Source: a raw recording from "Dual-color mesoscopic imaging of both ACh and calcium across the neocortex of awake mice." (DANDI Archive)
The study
The authors image acetylcholine (ACh) and calcium together across the dorsal neocortex of awake, head-fixed mice free to run on a wheel, while tracking running, pupil and face, to study how ACh release varies over space and time and relates to behavioural state and cortical activity.

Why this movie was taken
It is one of many sessions (spontaneous, visual stimulation or air puff); this excerpt was not chosen for its content. Adult C57BL/6J mouse, virus injected at birth, widefield through intact skull; single cells not resolved. Left panel: ACh3.0 (extracellular ACh), -0.9 to +1.7% dF/F; right: simultaneous jRCaMP1b (neuronal calcium), -1.6 to +2.7%; brighter is higher. Both hemispheres, anterior up (possibly mirrored or rotated); midline and surroundings masked. Haemodynamically corrected, smoothed, 3 frames averaged; 200 frames, 0-59.7 s, about 0.3 s apart. No spatial scale. Small gratings (20 degrees, 2 Hz), 2 s each, start at 3.9 s (50% contrast), 10.9 (20%), 18.0 (5%), 25.0 (5%), 32.0 (2%), 39.1 (100%), 46.1 (10%) and 53.1 (50%). Locomotion: 24.2-30.8 and 52.3-56.3 s.

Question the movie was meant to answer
Do ACh and calcium signals change across the cortex, where and when, and is any change related to gratings or locomotion?

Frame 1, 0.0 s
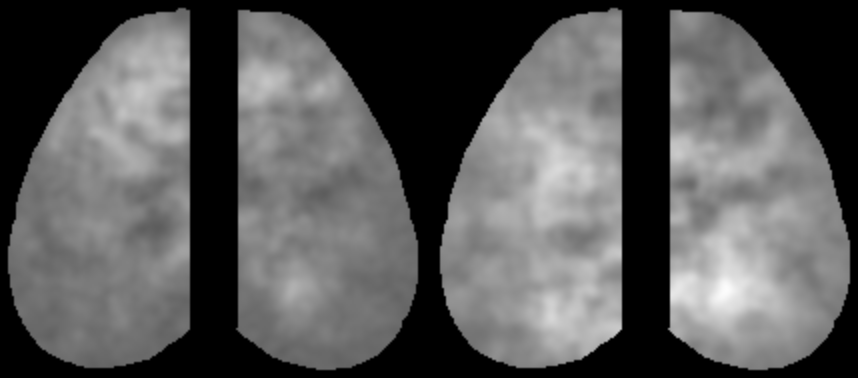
Cholinergic axons from the basal forebrain release acetylcholine across the dorsal neocortex of this awake mouse. ACh3.0 reports the transmitter outside cells, while jRCaMP1b reports summed calcium from local neurons and their processes, each pixel pooling many of them. From other work, basal forebrain neurons fire more with arousal, running and facial movement, and the ACh they release acts on muscarinic and nicotinic receptors to shift cortical excitability. Gratings instead drive visual cortex through retina and thalamus, mainly opposite the stimulated eye. The experiment therefore asks whether weak and strong gratings, and two running bouts, change ACh and calcium locally or across the whole cortex.

Now the mouse is not running and no grating has appeared, so the patterns are presumably ongoing activity. ACh is modestly raised over frontal, medial cortex in both hemispheres and near baseline over most posterior and lateral cortex. Calcium has a different map: it is highest in a posterior patch of one hemisphere, probably in or beside visual cortex, with weaker activity in the other hemisphere's central and posterior cortex. A faint ACh spot overlies that patch, which could be local release or residual haemodynamic signal. Cortical activity and ACh thus already differ regionally before any stimulus; one frame cannot show their dynamics.

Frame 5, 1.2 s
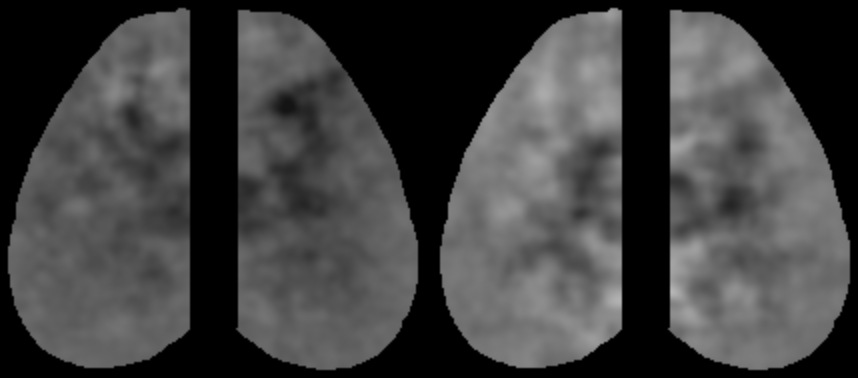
Frontal cortex receives a brief pulse of acetylcholine that is then withdrawn, with no grating or running to explain it. ACh3.0 brightens over medial frontal cortex of both hemispheres at 0.3-0.6 s, fades by 0.9 s, and by 1.2 s much of frontal and central-medial cortex is below its earlier level. Such bilateral timing suggests shared basal forebrain drive, perhaps from a small arousal change or facial movement not shown here. Once release slows, acetylcholinesterase probably clears the transmitter; the patchy dark spots could also include residual blood-volume signal.

Calcium follows another course. It drops across much of cortex within 0.3 s, but posterior medial activity persists in both hemispheres until about 0.6 s before weakening, while central-medial cortex stays low. Frontal calcium is slightly higher as ACh falls there, so local ACh and neuronal activity are not simply coupled. The posterior ACh spot fades with the calcium patch, leaving its origin unresolved.

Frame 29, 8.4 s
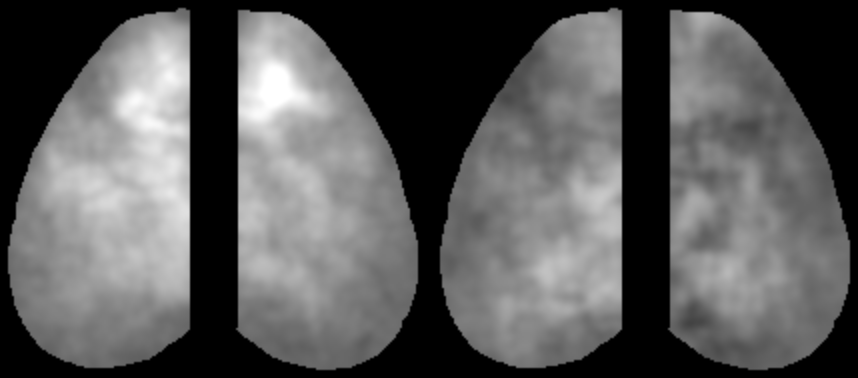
Basal forebrain axons probably release a strong, widespread pulse of acetylcholine at about 8.4 s, after frontal ACh had stayed low for several seconds. Central ACh3.0 edges up at 8.1 s, then within one 0.3 s step medial frontal and central cortex jump to about +1% on both sides, with posterior cortex about half as high. Near-synchronous bilateral release fits a shared arousal signal. No running bout is scored, but the wheel moves slightly (mean 0.7 cm/s over 6-9 s), so a small body or facial movement is plausible.

Neuronal calcium had gone through an unstable lull: it is widely low from 2.7 s and deepest at 4.2 s, about -1.3% in central cortex. The 50% grating (3.9-5.9 s) started only at the end of that decline, so it did not begin the lull, and it brings no ACh rise and no early calcium rise in posterior-lateral, probably visual, cortex. A bright spot beside the posterior midline at 2.1-3.0 s sits near large vessels and may be residual blood signal. Frontal calcium peaks briefly at 7.2 s while frontal ACh is still low, and is modestly raised again by 8.1 s. At 8.4 s central and posterior calcium rises with ACh, more in one hemisphere, so the two signals are linked but not locked.

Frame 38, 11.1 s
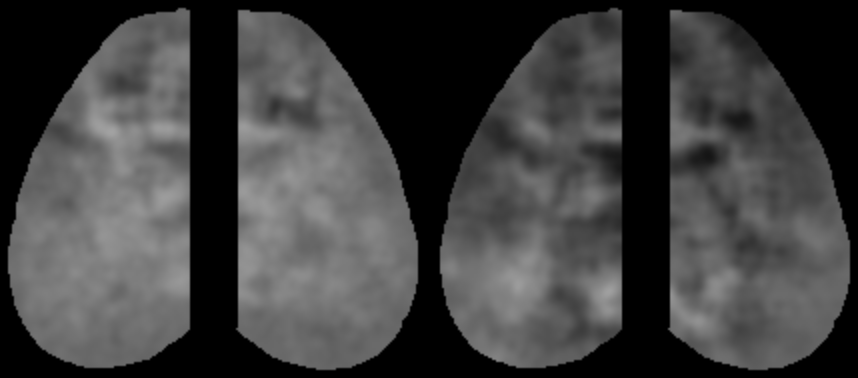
The cholinergic surge ends in stages: acetylcholine falls first over central and posterior cortex and lasts longest frontally. ACh3.0 is near baseline over the posterior half by 9.0-9.3 s, stays at about +0.8% in medial frontal cortex of both hemispheres until 9.9 s, then fades at 10.2 s and is at baseline by 10.5-10.8 s. Probably the frontal axons keep releasing longer, or frontal levels were simply higher to begin with, while acetylcholinesterase clears the rest. Pupil area is larger over 9-12 s than before, supporting raised arousal.

Medial frontal neurons stay active alongside the transmitter: their calcium is high from 8.7 to 9.9 s and falls in the same step as frontal ACh. Cholinergic excitation or a shared arousal drive could explain this coupling. Calcium is widely low by 11.1 s, most strongly frontally, with dark bands that may be movement or residual blood signal.

Against that fall, posterior-lateral cortex of one hemisphere, about where primary visual cortex lies, brightens at 11.1 s, in the first fraction of a second of the 20% grating. Its gain over the matching area opposite is about 0.8%, so this is probably a visual response in the hemisphere opposite the stimulated eye.

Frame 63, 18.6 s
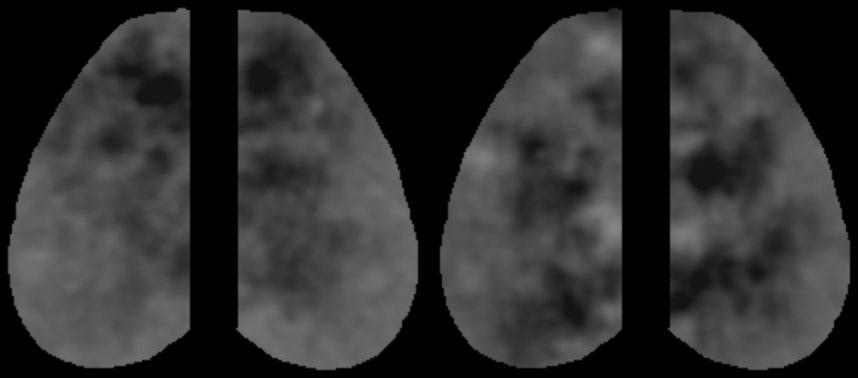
A second cholinergic pulse spreads over cortex, this time appearing centrally before frontally, and then tone sinks as low as at any time before. ACh3.0 is low frontally to 12.6 s; at 12.9 s it jumps to about +0.8% in central cortex while frontal cortex lags, and frontal ACh peaks at 13.8-14.1 s and is low again by 14.7 s. Central and posterior ACh then rises slightly and intermittently at 16.2-17.4 s while frontal ACh stays low, so release is not one uniform cortical signal. By 18.6 s ACh has fallen broadly, deepest frontally; residual blood signal could exaggerate the darkest spots.

Central and posterior neurons join the pulse, calcium rising at 12.9 s on both sides. The pulse starts as the 20% grating ends, but the wheel also moves slightly (mean 0.6 cm/s), so movement or spontaneous arousal fits as well. The probable visual response in one posterior-lateral hemisphere peaks by 11.4 s and has largely decayed by 12.3 s, while the grating is still on, as an onset response that adapts would. Posterior medial calcium is already falling at 17.4 s, before the 5% grating, and central and posterior calcium is patchily low at 18.6 s, suggesting a spontaneous lull rather than visual suppression.

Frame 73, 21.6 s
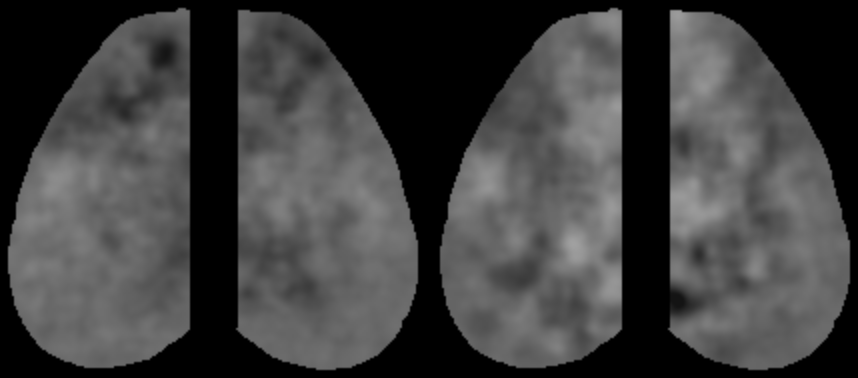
Cholinergic tone passes its trough and recovers haltingly, with frontal cortex behind the rest. ACh3.0 falls further across medial frontal cortex of both hemispheres at 19.2 s, to about -0.7%. Central and posterior ACh returns to baseline at 20.4 s, sinks again from 20.7 to 21.3 s, and is back by 21.6 s, while frontal ACh stays below baseline throughout. Basal forebrain axons probably release in weak, uneven bouts, with frontal inputs relatively quiet.

Cortical neurons recover in a different order: frontal calcium rises above baseline on both sides at 19.5 s and more strongly at 20.4 s, whereas central and posterior cortex stays low, dips again at 21.3 s, and only then brightens along the midline at 21.6 s. Frontal activity therefore does not need raised ACh here, and glutamatergic thalamic or cortical drive probably supports it. The 5% grating (18.0-20.0 s) brings no posterior calcium rise in either hemisphere, and this recovery precedes running by more than 2 s, so neither clearly explains it.

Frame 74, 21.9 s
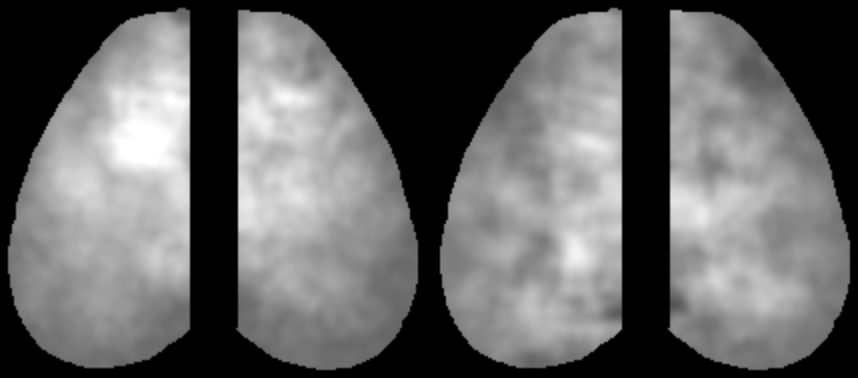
Cortex switches from a lull to a brief, widespread burst within about 0.3 s, with acetylcholine and neuronal calcium rising together. ACh3.0 climbs from at or below baseline to about +1.2% in central and +1.0% in medial frontal cortex of both hemispheres, and half that posteriorly. An intense patch in one hemisphere's frontal-central, probably motor, cortex stands out. The bilateral rise probably reflects a synchronous volley from basal forebrain axons; the one-sided patch could be denser local release, uneven sensor expression or movement, since fine stripes appear near the midline in the calcium map.

Calcium rises in the same step, by about 1.3% in central cortex, 1.3% in posterior cortex and 0.5-0.9% frontally, so neurons across the cortex join in rather than staying behind. One shared arousal or movement drive could recruit both systems.

The 5% grating ended 1.9 s ago and running starts 2.3 s later, so neither directly explains the burst. A twitch or whisking bout is possible: in other work, cholinergic axon activity rises sharply at facial movements and before walking (PMC10238096).

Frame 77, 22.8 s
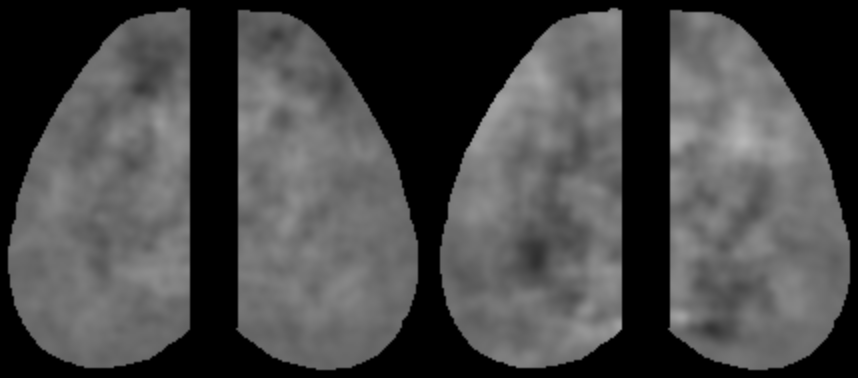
Cortical acetylcholine falls back almost as abruptly as it rose, so whatever drove the burst was not sustained. ACh3.0 halves in both hemispheres by 22.2 s, holds a mild elevation over medial frontal and central cortex to 22.5 s, and by 22.8 s is near baseline over most cortex and patchily low at the frontal pole. Basal forebrain axons probably stopped firing and acetylcholinesterase cleared the transmitter. The intense one-sided patch vanishes within one frame, whereas the frontal surge at 8.4 s took over a second to fade, which makes movement or residual blood signal more likely for the patch than for the bilateral rise.

Neuronal calcium also falls quickly, lingers slightly raised in central cortex at 22.5 s, and by 22.8 s is low in central and posterior patches on both sides but still mildly raised in one hemisphere's frontal-central cortex, where ACh is not. No grating is on and running is still 1.4 s away, so any arousal shift here was transient, not a steady build-up to running.

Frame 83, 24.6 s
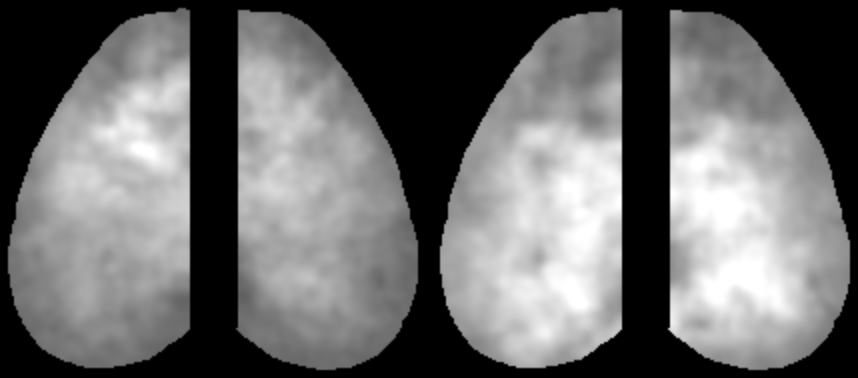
Running begins at 24.2 s, and the cortex switches state within about half a second, probably because arousal and motor circuits recruit basal forebrain axons and cortical networks together. Frontal ACh instead deepens to a bilateral low at 23.7 s, so it shows no steady build-up. At 24.3 s ACh3.0 surges in both hemispheres, first and strongest in central cortex (about +1%), with medial frontal cortex at half that and the posterior margin weakest; by 24.6 s frontal levels are catching up, more in one hemisphere.

Neuronal calcium is widely low at 24.0 s, deepest frontally, yet its rise also starts in the 24.3 s frame. It climbs more slowly than ACh, to about +2% across central and posterior cortex by 24.6 s, while frontal cortex is only mildly raised. The next grating starts at 25.0 s, so this is not visually evoked. Running-related thalamic, sensory and neuromodulatory input probably contributes. Indicator kinetics may explain the slower climb, so the order of the peaks says little about whether ACh drives it. The differing maps argue against one shared movement artefact, though some may remain.

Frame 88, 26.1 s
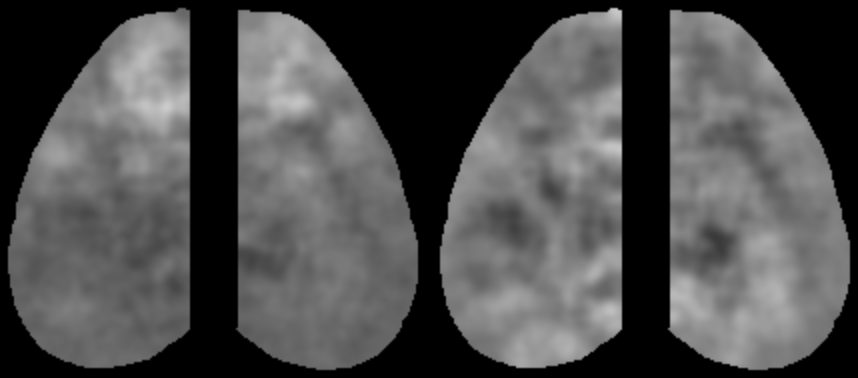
The cortex's response to running onset is a transient: acetylcholine and calcium both peak within about 0.7 s and then collapse, although the mouse keeps running. ACh3.0 is highest at 24.9 s over medial frontal and central cortex of both hemispheres, then falls, and posterior cortex is near or slightly below baseline by 25.8 s. Basal forebrain axons probably fire phasically at the transition, then slow while acetylcholinesterase clears the transmitter. Running also dilates cortical vessels within a second or two, so imperfect blood correction could exaggerate the fall.

Calcium peaks in the same frame as ACh, at about +2.3% in central cortex. It declines unevenly until 25.8 s, then drops widely by 26.1 s, leaving central patches low and posterior cortex mildly raised. The 5% grating began at 25.0 s, but posterior activity was already high and falling, so no visual response can be separated.

Medial frontal ACh rises again on both sides at 26.1 s without matching calcium, possibly renewed frontal release.

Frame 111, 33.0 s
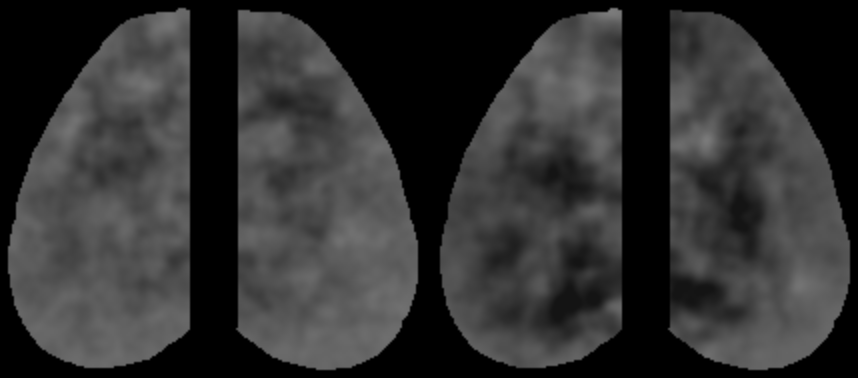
Running sustains a regional cholinergic state that outlasts the run by about a second, whereas neuronal calcium drops as soon as the mouse stops. Frontal ACh3.0 dips nearly to baseline at 26.7-27.0 s, then stays raised over medial frontal cortex on both sides from 27.3 s, reaching +0.7 to +0.9% at 30.0-30.6 s, more strongly in one hemisphere, while posterior ACh stays near baseline apart from a small rise at 28.2-29.1 s. Frontal basal forebrain inputs probably keep firing while the widespread surge is over. The pupil dilates to 138-160% of its median, and sustained cholinergic axon activity with a wide pupil is known during walking (PMC5105162).

Calcium rebounds from 26.4 s, first in one hemisphere, and stays high across central and posterior cortex to 30.6 s, including after the 5% grating ends, favouring running-related drive.

Running stops at 30.8 s. Central calcium falls from about +1% to near baseline at 30.9 s, rebounds briefly at 31.5 s, and is deeply low in central and posterior medial cortex by 33.0 s. Frontal ACh holds to 31.8 s and is below baseline by 32.7-33.0 s. Lost locomotor drive probably explains this better than the faint 2% grating begun at 32.0 s; residual blood signal could deepen the low.

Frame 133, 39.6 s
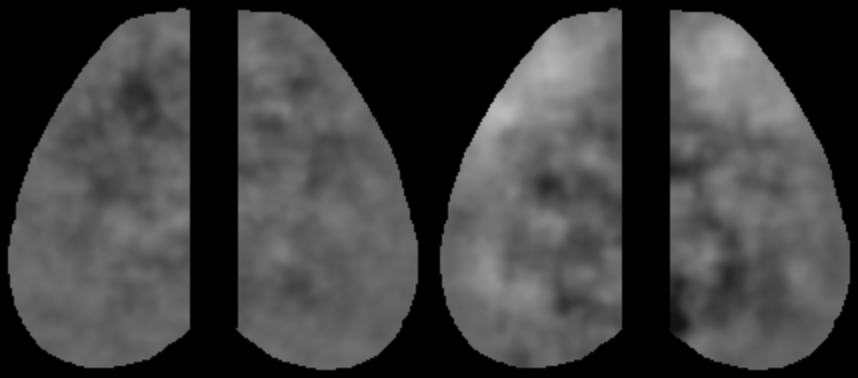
After running, the cortex settles into a low-cholinergic state, and its neurons then swing from a widespread lull to frontal activation without extra acetylcholine. Frontal ACh3.0 sinks on both sides by 34.2 s and stays low to 37.2 s, while posterior cortex changes least. It recovers at 37.5-37.8 s, dips again at 38.4-39.3 s and remains patchily low frontally at 39.6 s. Basal forebrain axons probably fire less in this quieter state, as the pupil shrinks back, though post-running vessel changes could deepen the low.

Neuronal calcium recovers only unevenly from its post-running trough, then falls across most cortex at 38.4 s, deepest frontally. By 39.6 s frontal and anterior-lateral calcium is high in both hemispheres. This resembles the slow, synchronous fluctuations of quiet wakefulness, probably driven by corticocortical and thalamic input, although movement or startle could contribute.

The 100% grating began 0.5 s earlier. From 39.3 s posterior-lateral calcium of one hemisphere, the same one as with the 20% grating, stands about 0.8% above its counterpart, so visual cortex has probably responded through its thalamic input while ACh there stays near baseline. The frontal rise is a separate event.

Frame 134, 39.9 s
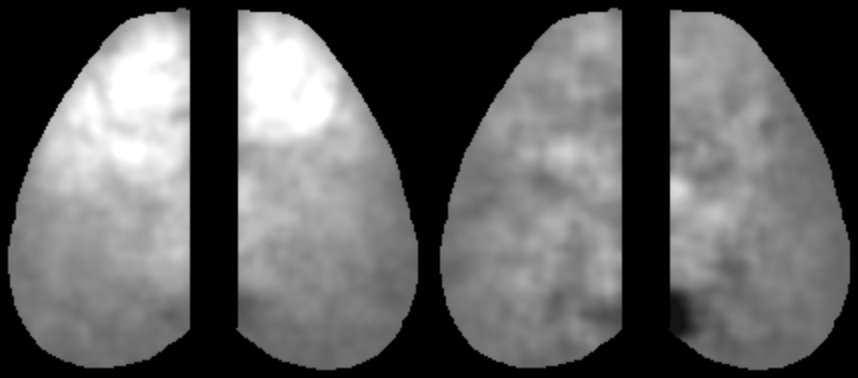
Basal forebrain axons probably release a strong, synchronous pulse of acetylcholine, ending the low-cholinergic state within about 0.3 s. ACh3.0 jumps over medial frontal cortex of both hemispheres to about +1.5%, beyond the display range in places, with about +1% in central cortex and least posteriorly. Its posterior edge is sharp on one side, perhaps reflecting uneven input or sensor expression.

Frontal neurons stay active as the transmitter arrives: frontal calcium, already raised at 39.6 s, reaches about +0.75%, and central cortex rises from below baseline to +0.9% on both sides. Frontal activity thus leads the ACh pulse by one frame and then overlaps it, so a shared arousal or facial-movement drive could recruit both.

The mouse is not running and mean pupil area barely changes. The 100% grating began 0.8 s ago, so alerting is plausible, but similar frontal surges occurred without gratings. The probable visual response in one posterior-lateral hemisphere is already fading. The deep low beside the posterior midline recurs with earlier surges near large vessels, so it is more likely residual blood signal than neuronal silence.

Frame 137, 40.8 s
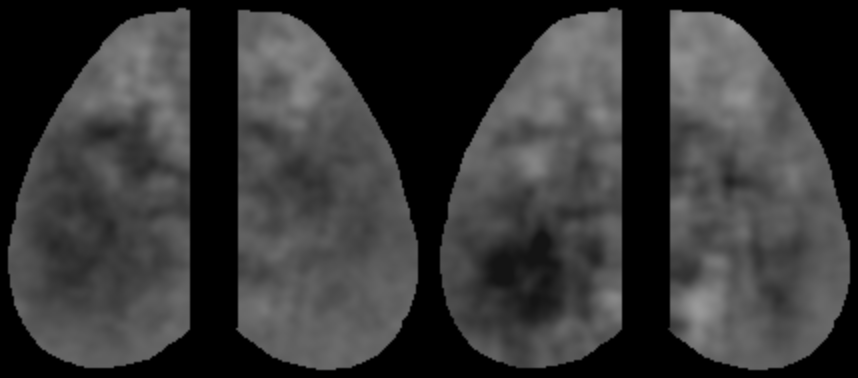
The frontal acetylcholine pulse ends within about a second while the 100% grating is still on, so cholinergic tone does not follow the stimulus's duration. ACh3.0 stays beyond the display range in medial frontal cortex of both hemispheres at 40.2 s, shrinks toward the frontal pole by 40.5 s, and is near baseline at 40.8 s, when central cortex dips below baseline on both sides. Basal forebrain axons probably stopped firing and acetylcholinesterase cleared the rest, a profile fitting brief alerting or spontaneous arousal.

Neuronal calcium starts falling by 40.2 s, while frontal ACh is still high. By 40.8 s posterior-lateral cortex of one hemisphere is deeply low, about -1%, covering the place that had brightened just after grating onset. Suppression after the visual response, or vessels dilating over the cortex that had been active, could produce this one-sided low; a partly overlapping ACh dip favours some blood signal. A patch of posterior medial cortex in the other hemisphere brightens at the same time, about 1.7 s after grating onset, late for a direct visual response.

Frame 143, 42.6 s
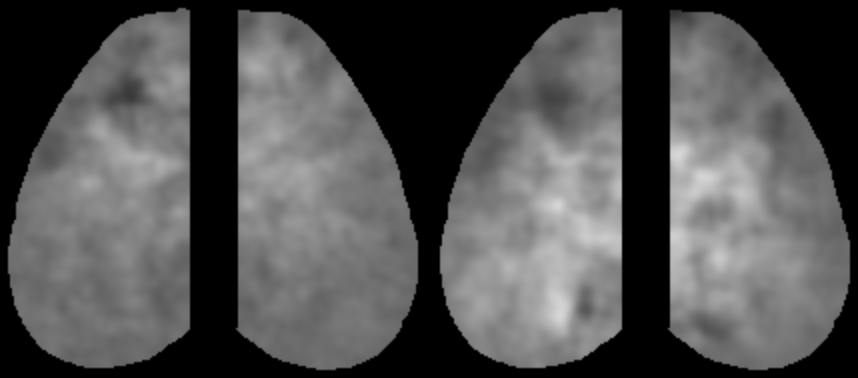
Cortical acetylcholine falls back to its quiet level after the frontal pulse, then both signals rebound within about 0.3 s, suggesting a brief shift into a more aroused state. ACh3.0 reaches a bilateral low in medial frontal and central cortex by 41.4-41.7 s that lasts to 42.3 s, with the posterior margin least affected. Frontal cortex is hardly lower than before the pulse, and central cortex only slightly so, so release probably just subsided while acetylcholinesterase cleared the remainder; vessel dilation after the pulse could deepen the low. By 42.6 s ACh is above baseline across most of both hemispheres, centrally more than frontally, but one frontal-lateral patch stays low.

Neuronal calcium's one-sided posterior-lateral low halves at 42.0 s and is gone by 42.3 s, while ACh is still low, so its recovery did not need more ACh. At 42.6 s central and posterior calcium rises strongly on both sides, leaving frontal cortex near baseline. This resembles the pattern at running onset, yet the mouse is not running, so locomotion is not required; whisking or another facial movement may recruit it. The 100% grating ended 1.5 s earlier, making a direct visual response unlikely.

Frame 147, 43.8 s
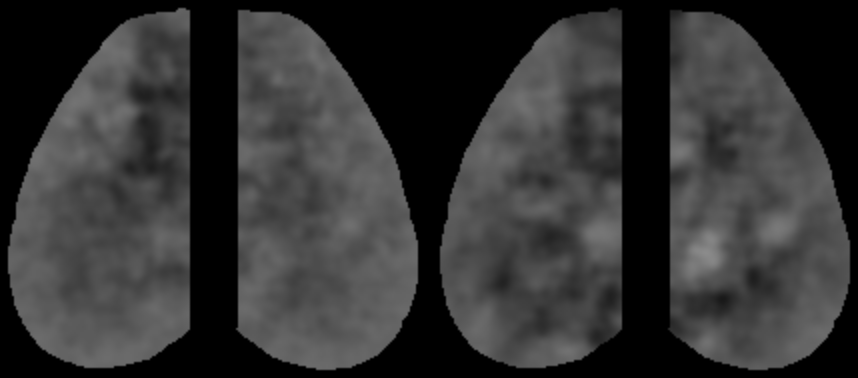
The aroused state suggested at 42.6 s lasts under a second: calcium activity subsides first, then a frontal acetylcholine pulse peaks and collapses. ACh3.0 spreads and peaks at 42.9 s over medial frontal cortex of both hemispheres, filling in the patch that had stayed low. It weakens by 43.2 s, is near baseline by 43.5 s, and is low along medial frontal and central cortex by 43.8 s. Basal forebrain axons probably fired briefly, then stopped as acetylcholinesterase cleared the transmitter. With no running or grating, this is presumably spontaneous or linked to facial movement.

Central and posterior calcium is already falling as ACh peaks and is patchily low by 43.5-43.8 s, so the peak in ACh did not sustain this activity. A few posterior medial and central patches are raised at 43.8 s, perhaps local cortical activity persisting within the lull. ACh and calcium lows overlap in one hemisphere's medial frontal cortex, where residual blood signal or movement could deepen both.

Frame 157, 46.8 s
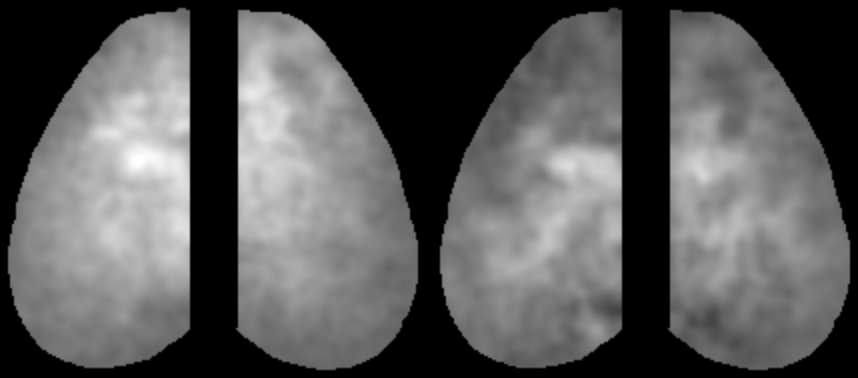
Cortex leaves a two-second low-cholinergic lull and switches within about 0.6 s to a more aroused pattern, with acetylcholine and calcium rising together. ACh3.0 sits near -0.5% over medial frontal and central cortex of both hemispheres from 44.4 s and stays low until 46.2 s, probably reflecting weak basal forebrain output. Central and posterior ACh edges up at 46.5 s before frontal cortex, and by 46.8 s ACh is high across both hemispheres, about +1% centrally and somewhat less in medial frontal cortex, probably from a synchronous burst of release.

Calcium fluctuates locally during the lull, including a brief posterior band at 45.3 s, mainly in one hemisphere, so patchy cortical activity continues at low ACh. By 46.8 s central calcium reaches about +1% and posterior half that on both sides, while frontal cortex lags, as at running onset and 42.6 s, yet the mouse is not running.

The 10% grating began 0.7 s earlier, so alerting is possible. Calcium in the hemisphere that answered stronger gratings rises only slightly more than its counterpart, within its spontaneous range, so a weak visual response is unproven and the bilateral central pattern favours arousal or facial movement. A shared bright central patch on one side could include movement artefact.

